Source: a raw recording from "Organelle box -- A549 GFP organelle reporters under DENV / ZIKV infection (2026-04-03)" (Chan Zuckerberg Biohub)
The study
Live A549 human lung adenocarcinoma cells, each well carrying one of six GFP-tagged organelle markers, were imaged in 3D every 6 h on a spinning-disk confocal in two uninfected wells, one dengue-infected well and one Zika-infected well per marker.

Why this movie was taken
It is one uninfected control field (well A3) from a collection made to follow organelles with and without virus; it was not chosen for what it shows. Left: GFP-tagged PNPLA2, a lipid droplet marker, as the archive's maximum projection, which may not span the whole cell depth. Right: label-free phase of the same field, one plane, reconstructed from brightfield. There are only 4 frames, at 0, 6, 12 and 18 h after the first, so cells can move, divide or detach unseen between them. 0.352 µm per pixel. Fluorescence is reduced in size, shown at fixed contrast with gamma 0.7, and the brightest parts can saturate; bleaching, drift and focus are not corrected. No channel reports infection; the machine-predicted nucleus and membrane channels are not shown.

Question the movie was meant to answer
Without virus, how do the PNPLA2 signal's brightness and distribution, and the cells' number, shape and position, compare across the four time points?

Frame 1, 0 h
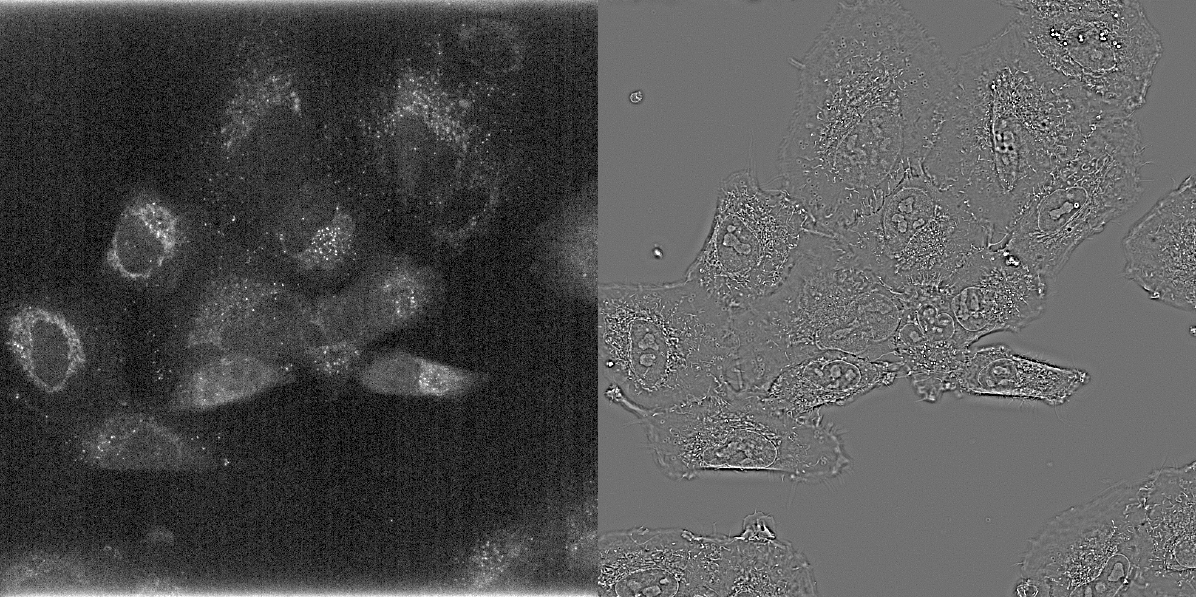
These A549 lung adenocarcinoma cells store surplus fatty acids as triacylglycerol in lipid droplets. PNPLA2 (adipose triglyceride lipase) begins the breakdown of that store, cutting off the first fatty acid for oxidation, membrane synthesis or signalling. Work in other cells shows that it reaches droplets from the ER and that partners such as ABHD5 activate it and G0S2 inhibits it. The GFP signal therefore reports where the lipase is and how much there is, not its activity or the amount of fat. Dengue virus is known to remodel droplet metabolism, so this uninfected well shows how much the pattern varies without virus.

At the start the cells form a loose island of roughly a dozen, with others at the field margins and open substrate between. Most are flat and well spread, with clear nuclei and nucleoli; none is plainly rounded for mitosis. PNPLA2 marks fine puncta, probably droplets, often clustered on one side of the nucleus. Two cells on one flank instead carry it around a dark nucleus, perhaps with an ER-bound share. Narrower cells at the island's free edge add a diffuse haze, which may be unbound lipase or simply greater cell thickness. Expression and droplet load thus already differ between neighbours.

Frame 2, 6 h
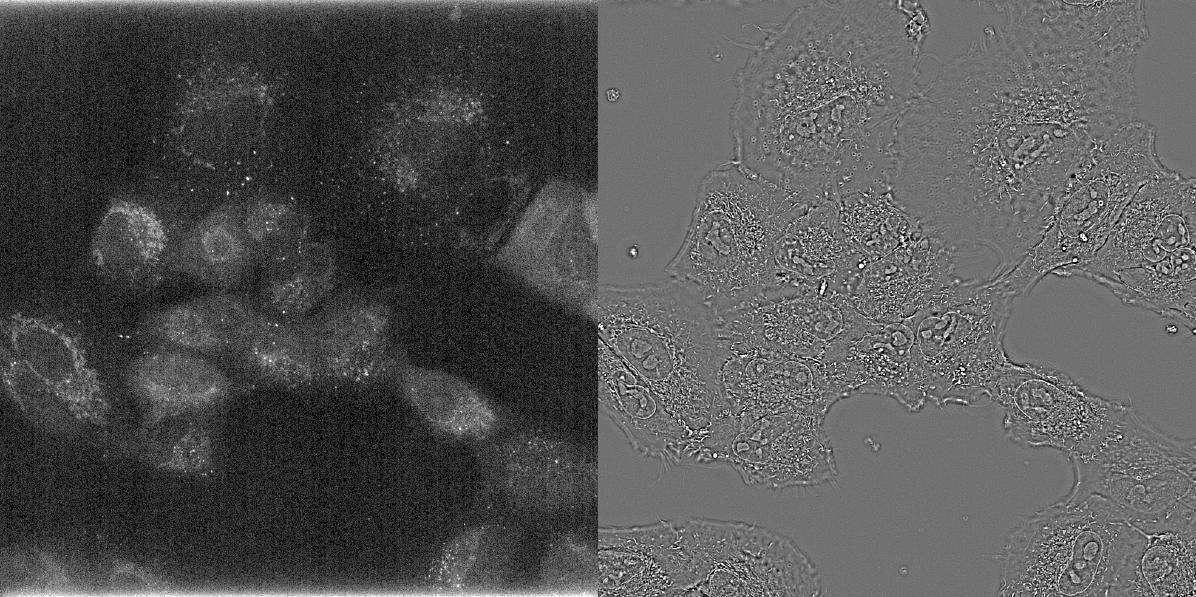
The island is becoming more crowded and joining its neighbours, while its droplet-like PNPLA2 signal thins out. Where one broad cell lay at its centre, several compact cells now sit close together, and two nuclei lie at the flank where one was clear. Division and respreading within the 6 h gap is a likely cause, but no mitosis was caught and inward migration could contribute. The narrow edge cell has moved outward by roughly 20 µm and spread, and now links the island to cells beyond it. The free edges between them curve smoothly inward, as expected of contractile actin pulling between adhesions, though actin is not labelled.

PNPLA2 is still punctate and often beside the nucleus, but puncta per cell-covered area have fallen by about a third. The dense cluster in the central cell has given way to fewer, dimmer puncta spread among the compact cells, and the right-hand broad cell has lost about half of its bright puncta without dividing, so sharing between daughters cannot be the whole cause. Lipolysis, release of lipase from droplets or local focus could contribute. Cellular signal away from puncta has not dimmed overall, so uniform bleaching is a poor explanation. The diffusely labelled cells at the right margin, already in view at 0 h, now show at least two nuclei and meet the island along its upper side; part of their apparent entry is a sideways shift of the field.

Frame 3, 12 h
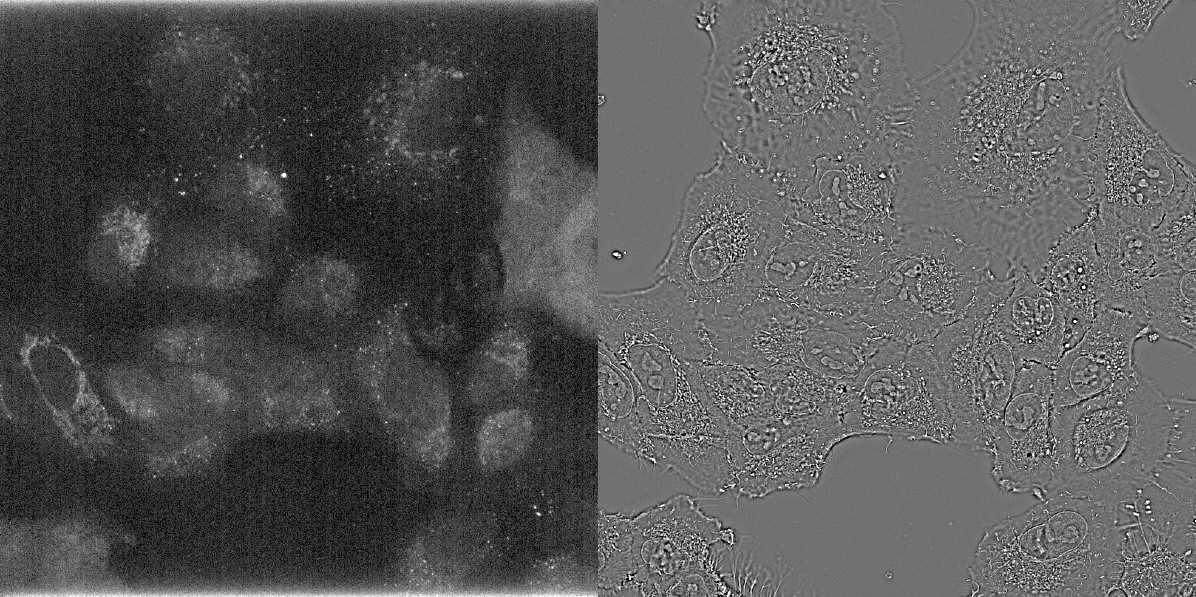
The separate groups are knitting into a continuous sheet. The pocket of open space between the former bridge cell and the right-hand neighbours, already linked above it, is now largely filled by several compact cells. Migration into the gap, respreading and division could all contribute, but no mitosis was caught. The remaining lower gap keeps a smooth, inward-curved edge, still suggesting contractile tension. The two broad upper cells stay flat beside this crowding, though the left one's nucleus has moved roughly 20 µm upward, away from the island's centre.

PNPLA2 has not shifted to one common pattern. In the right-hand broad cell some signal now forms larger, softer patches over rounded bodies visible in phase, where fine dots dominated before. They could be enlarged droplets, or lysosome-related bodies that took up droplet material. One left-hand cell has a tighter juxtanuclear cluster, while a flank cell keeps the lipase wrapped around a dark nucleus. Two compact cells in the filled gap carry almost no PNPLA2 yet contain bright, refractile, droplet-like bodies, as did the weakly labelled cell nearby at 6 h. That shared feature makes descent or relocation from that cell plausible, and suggests that stored lipid, if that is what they hold, can go unreported where reporter expression is low. Near the lower right, a few bright PNPLA2 puncta lie on bodies strung beside thin cell fibres, probably material left by a retracting edge. The margin cells' lack of puncta fits unbound lipase, though defocus could blur small droplets.

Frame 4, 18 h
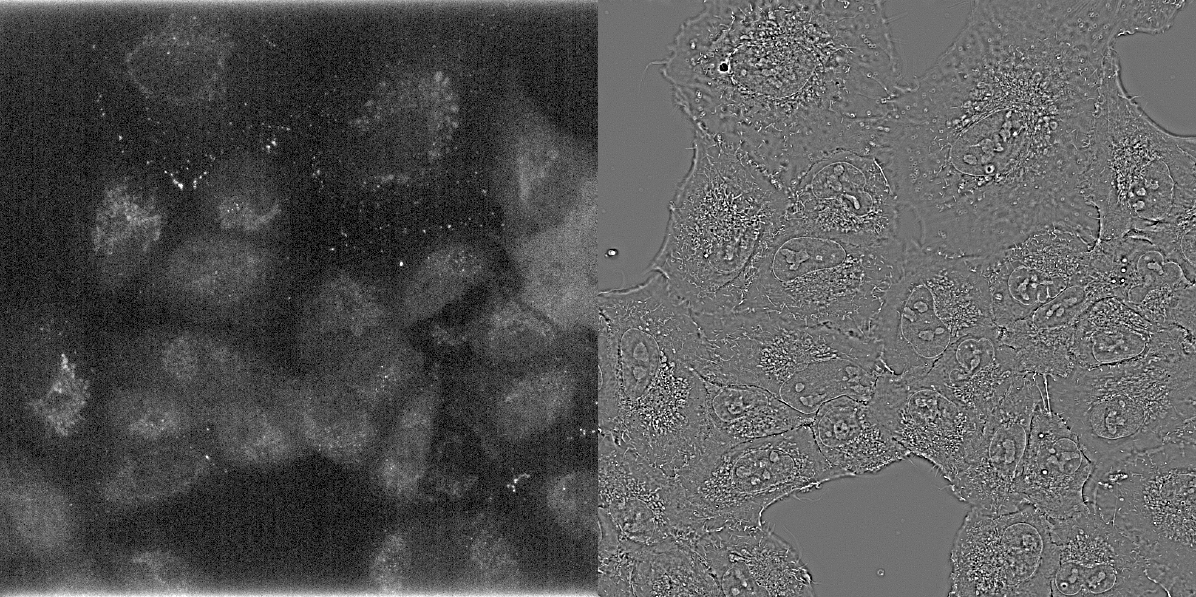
The sheet is closing and packing. The lower-left group has joined the island, shrinking the lower gap, whose edge is still smooth and inward-curved. Cells now cover about 85% of the field, up from just under 80% at 12 h. Compact cells fill more of the centre; migration and division could both contribute, but no mitosis was caught. The two broad upper cells remain spread and attached.

The decline in fine PNPLA2 puncta inside cells, begun by 6 h, continues. The right-hand broad cell has about half the bright puncta it had at 12 h, but still carries coarse patches over rounded bodies seen in phase; the left one, depleted by 12 h, keeps only a faint perinuclear rim. The flank cell's ring has become a cluster beside the nucleus, overlying granules seen in phase. Release from droplets, droplet consumption or lower lipase abundance could explain the loss. Diffuse signal has not fallen, so uniform bleaching is a poor explanation, and the remaining sharp puncta argue against overall defocus, but thicker cells may extend beyond the imaged depth. More bright puncta now stand at cell borders, overlying granules along the broad cells' edges. They could be peripheral droplets, or vesicles or debris left by moving cells. Almost unlabelled cells, some with refractile bodies, persist beside diffusely bright ones, suggesting lasting expression differences. Even without virus, then, the droplet-like PNPLA2 pattern keeps drifting as the culture fills.

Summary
PNPLA2 begins triacylglycerol breakdown when it reaches lipid droplets. The reporter shows lipase location and abundance, not lipolysis.

At 0 h a loose A549 island carried mostly perinuclear, droplet-like puncta, with two ring-like patterns at one flank. By 6 h compact cells occupied its centre, and puncta had already thinned both there and in the right-hand broad cell. By 12 h cells had filled most of the pocket toward the right-hand group, while juxtanuclear clusters, rings, diffuse signal and nearly unlabelled cells coexisted; one broad cell now carried coarser patches over rounded bodies. By 18 h the sheet had joined the lower-left group around a smaller gap, fine puncta were sparser still, and many compact cells carried mainly diffuse signal.

Division, migration and respreading probably built the sheet together, but no mitosis was caught. Redistribution from droplets, lipid consumption or lower lipase abundance could explain the loss of puncta. Diffuse signal held steady, which argues against uniform bleaching, although new synthesis could mask it and imaged depth could contribute.

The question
Largely, for pattern and crowding. Nuclei visible in phase number about 18, 22, 27 and 29 by eye, and cells cover about 60, 68, 79 and 85% of the field. The counts include entry and exit at the margins, helped by a sideways field shift of about 16 µm. Cells become more compact and connected at every step. The two broad upper cells stay spread; allowing for the shift, the left one's nucleus moved about 30 µm upward and the right one's wandered 10–25 µm from its start.

PNPLA2 changes from mainly perinuclear puncta through mixed patterns to fewer puncta and more diffuse signal in many cells. Bright puncta per cell-covered area fall by about a third by 6 h, half by 12 h and 60% by 18 h, while median cell signal above background does not fall. Three other uninfected fields from the two control wells also lose about half or more of their puncta density over 18 h, with median cell signal maintained in two and reduced by about a third in one. The decline is therefore common without virus and must be allowed for when reading infected wells. Some clusters persist, and the right-margin cells stay brightly diffuse. Lineage, droplet content and true protein abundance remain unresolved.

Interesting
1. In the right-hand broad cell, fine PNPLA2 dots give way by 12 h to larger, softer patches that coincide with rounded phase bodies and remain at 18 h. These may be enlarged droplets, or lysosomes or lamellar-body-like organelles that took up droplet material. Confidence in the shift is moderate, in its identity low. A neutral-lipid dye with PLIN2 and LAMP1, imaged through full depth, would distinguish these.

2. Bright PNPLA2 puncta lie outside the perinuclear clusters, a few at broad-cell borders by 12 h and more at 18 h, overlying granules in phase; others sit on bodies beside thin fibres at 12 h. They could be peripheral droplets, shed vesicles or migration remnants. In other cells, migrasomes of about 2 µm form on retraction fibres (PMC11473597), which fits the fibre-associated bodies but is unproven here. Frequent imaging with membrane and lipid dyes, then electron microscopy, would test this.

3. Cells with almost no PNPLA2 signal contain bright, refractile, droplet-like bodies from 6 h on. They may store lipid while expressing little reporter, so absence of PNPLA2 need not mean absence of droplets. Confidence in the bodies is high, but low that they are lipid. A neutral-lipid dye would settle it.

4. The broad cells show no evident division while smaller cells accumulate around them. They could be polyploid, senescent or slow-cycling. Confidence in their persistence is moderate, but low for any cause. Lineage tracking, DNA content, EdU and senescence markers would test it, and linking these to PNPLA2 would show whether cell state governs lipase distribution.

